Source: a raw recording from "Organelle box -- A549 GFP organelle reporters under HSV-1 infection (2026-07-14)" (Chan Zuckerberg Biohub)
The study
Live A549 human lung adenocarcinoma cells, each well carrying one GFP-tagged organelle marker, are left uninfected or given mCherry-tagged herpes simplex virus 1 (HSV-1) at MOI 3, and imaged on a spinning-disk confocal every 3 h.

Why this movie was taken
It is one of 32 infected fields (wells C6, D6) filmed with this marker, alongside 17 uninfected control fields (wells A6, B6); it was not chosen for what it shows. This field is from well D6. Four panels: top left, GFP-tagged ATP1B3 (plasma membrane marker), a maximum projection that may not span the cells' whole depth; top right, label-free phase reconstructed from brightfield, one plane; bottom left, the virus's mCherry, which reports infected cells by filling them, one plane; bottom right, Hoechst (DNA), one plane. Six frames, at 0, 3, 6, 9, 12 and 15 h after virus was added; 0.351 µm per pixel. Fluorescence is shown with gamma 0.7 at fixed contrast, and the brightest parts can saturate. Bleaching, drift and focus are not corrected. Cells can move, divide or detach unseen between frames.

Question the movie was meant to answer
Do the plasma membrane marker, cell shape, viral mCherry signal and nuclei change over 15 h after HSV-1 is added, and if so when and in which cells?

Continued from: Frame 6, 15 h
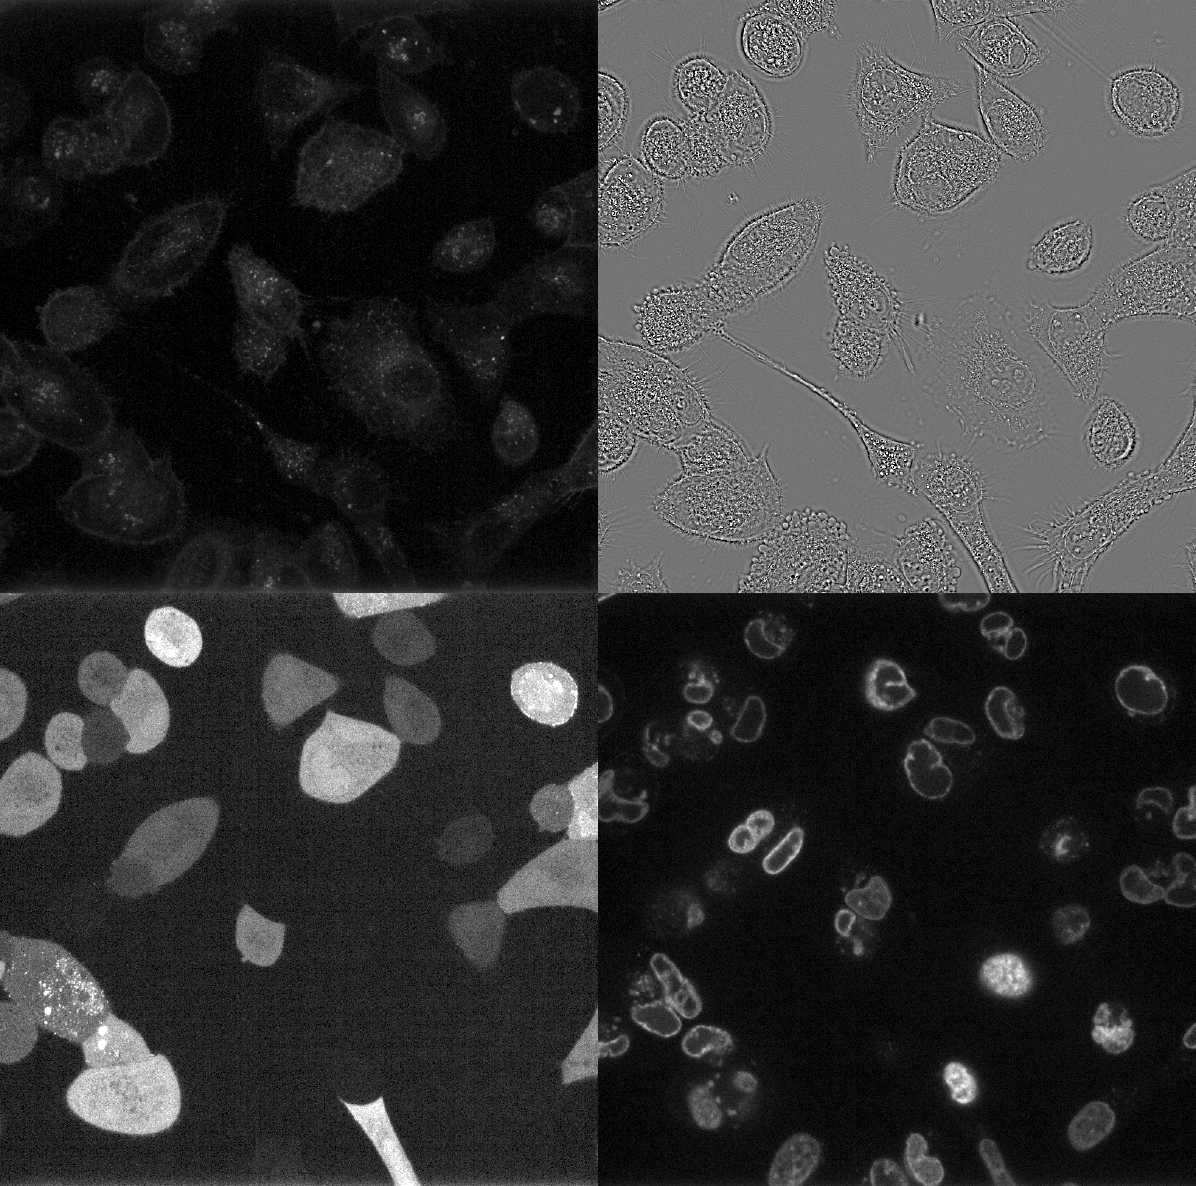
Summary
HSV-1 takes over the nucleus of these lung epithelial cells, and its mCherry reports viral gene expression. At 0–3 h no reporter is detectable. ATP1B3, a Na,K-ATPase subunit, outlines many contacts at 0 h; by 3 h its lines are thin and margins bear spikes. At 6 h about five cells turn faintly positive, and some nuclei show chromatin thinned inside and gathered at the rim, consistent with viral replication compartments pushing host DNA outward. Positives reach about 14 at 9 h, 24 at 12 h and 30 at 15 h, through staggered onset and brightening. The sheet breaks into clusters and strands, and strongly positive cells narrow or round: the central spindle at 12 h, the teardrop progressively from 9 h. By 15 h many infected nuclei are rims around dark interiors, and at least one pair of cells appears to have fused. ATP1B3 falls steadily and survives as faint outlines and puncta, probably partly internalised and partly lost. A large spread, reporter-negative cell keeps full chromatin.

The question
The movie answers much of it. Viral mCherry clearly rises from 6 h, cell by cell, to most cells by 15 h (9, 12 and 15 h frames). Nuclear change is also clear: chromatin margination appears by 6 h, spreads through 15 h, and mostly marks cells that are or become positive; in an uninfected field nuclei stay filled and cells still divide. Cell shape changes too. Gaps grow from about a tenth of the field at 3 h to about half at 12–15 h, while in two uninfected fields the sheet closes, so sheet breakup goes with virus exposure. Rounding is strongest in bright cells at 9–12 h, but reporter-negative cells retract as well, so undetected infection and bystander effects remain unseparated, and one cell was blebbing from 0 h. ATP1B3 dims at every interval, to about 70% of its starting signal at 3 h, half at 6 h and 15% at 15 h, against 74–79% at 15 h in the same two uninfected fields. Bleaching alone therefore doesn't explain the loss, nor does retraction, since the typical cell itself dims to about a fifth. Two other infected fields show the same decline. Whether the pump is degraded, not replaced under host shutoff or hidden inside the cell is not shown; in other work HSV-1 destroys host mRNA [PMC7925104] and probably sequesters many surface proteins internally [PMC7539533].

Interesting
1. The rounded former spindle and its reporter-negative neighbour become one broad, mCherry-filled body with two nuclei between 12 and 15 h. Its footprint rises from about 490 to 810 µm² while average reporter drops by a third with the total roughly kept, and ATP1B3 is shared throughout, suggesting fusion and mixing. A lens-shaped body left of centre may be a second case. Confidence is moderate to good for the first, lower for the second, since overlap remains possible. Test: minute-scale z-stacks, mixed dye-labelled cells, or virus lacking glycoprotein B.

2. Some nuclei remodel before or near reporter detection, such as the rimmed nucleus by the upper-left gap at 6 h. Reporter maturation may lag viral replication. Confidence is moderate, because focus varies. Test: ICP4 or ICP8 staining, and a viral polymerase inhibitor.

3. Two reporter-negative cells diverge through 15 h: one stays spread, while the cell with the multilobed nucleus seen at 0 h (not the spindle's) blebs and becomes compact. The first may have escaped infection or resisted it; the second could be a stressed bystander, infected below detection or abnormal beforehand. Confidence is low. Test: viral genome FISH, interferon-response staining, and longer imaging beside controls.

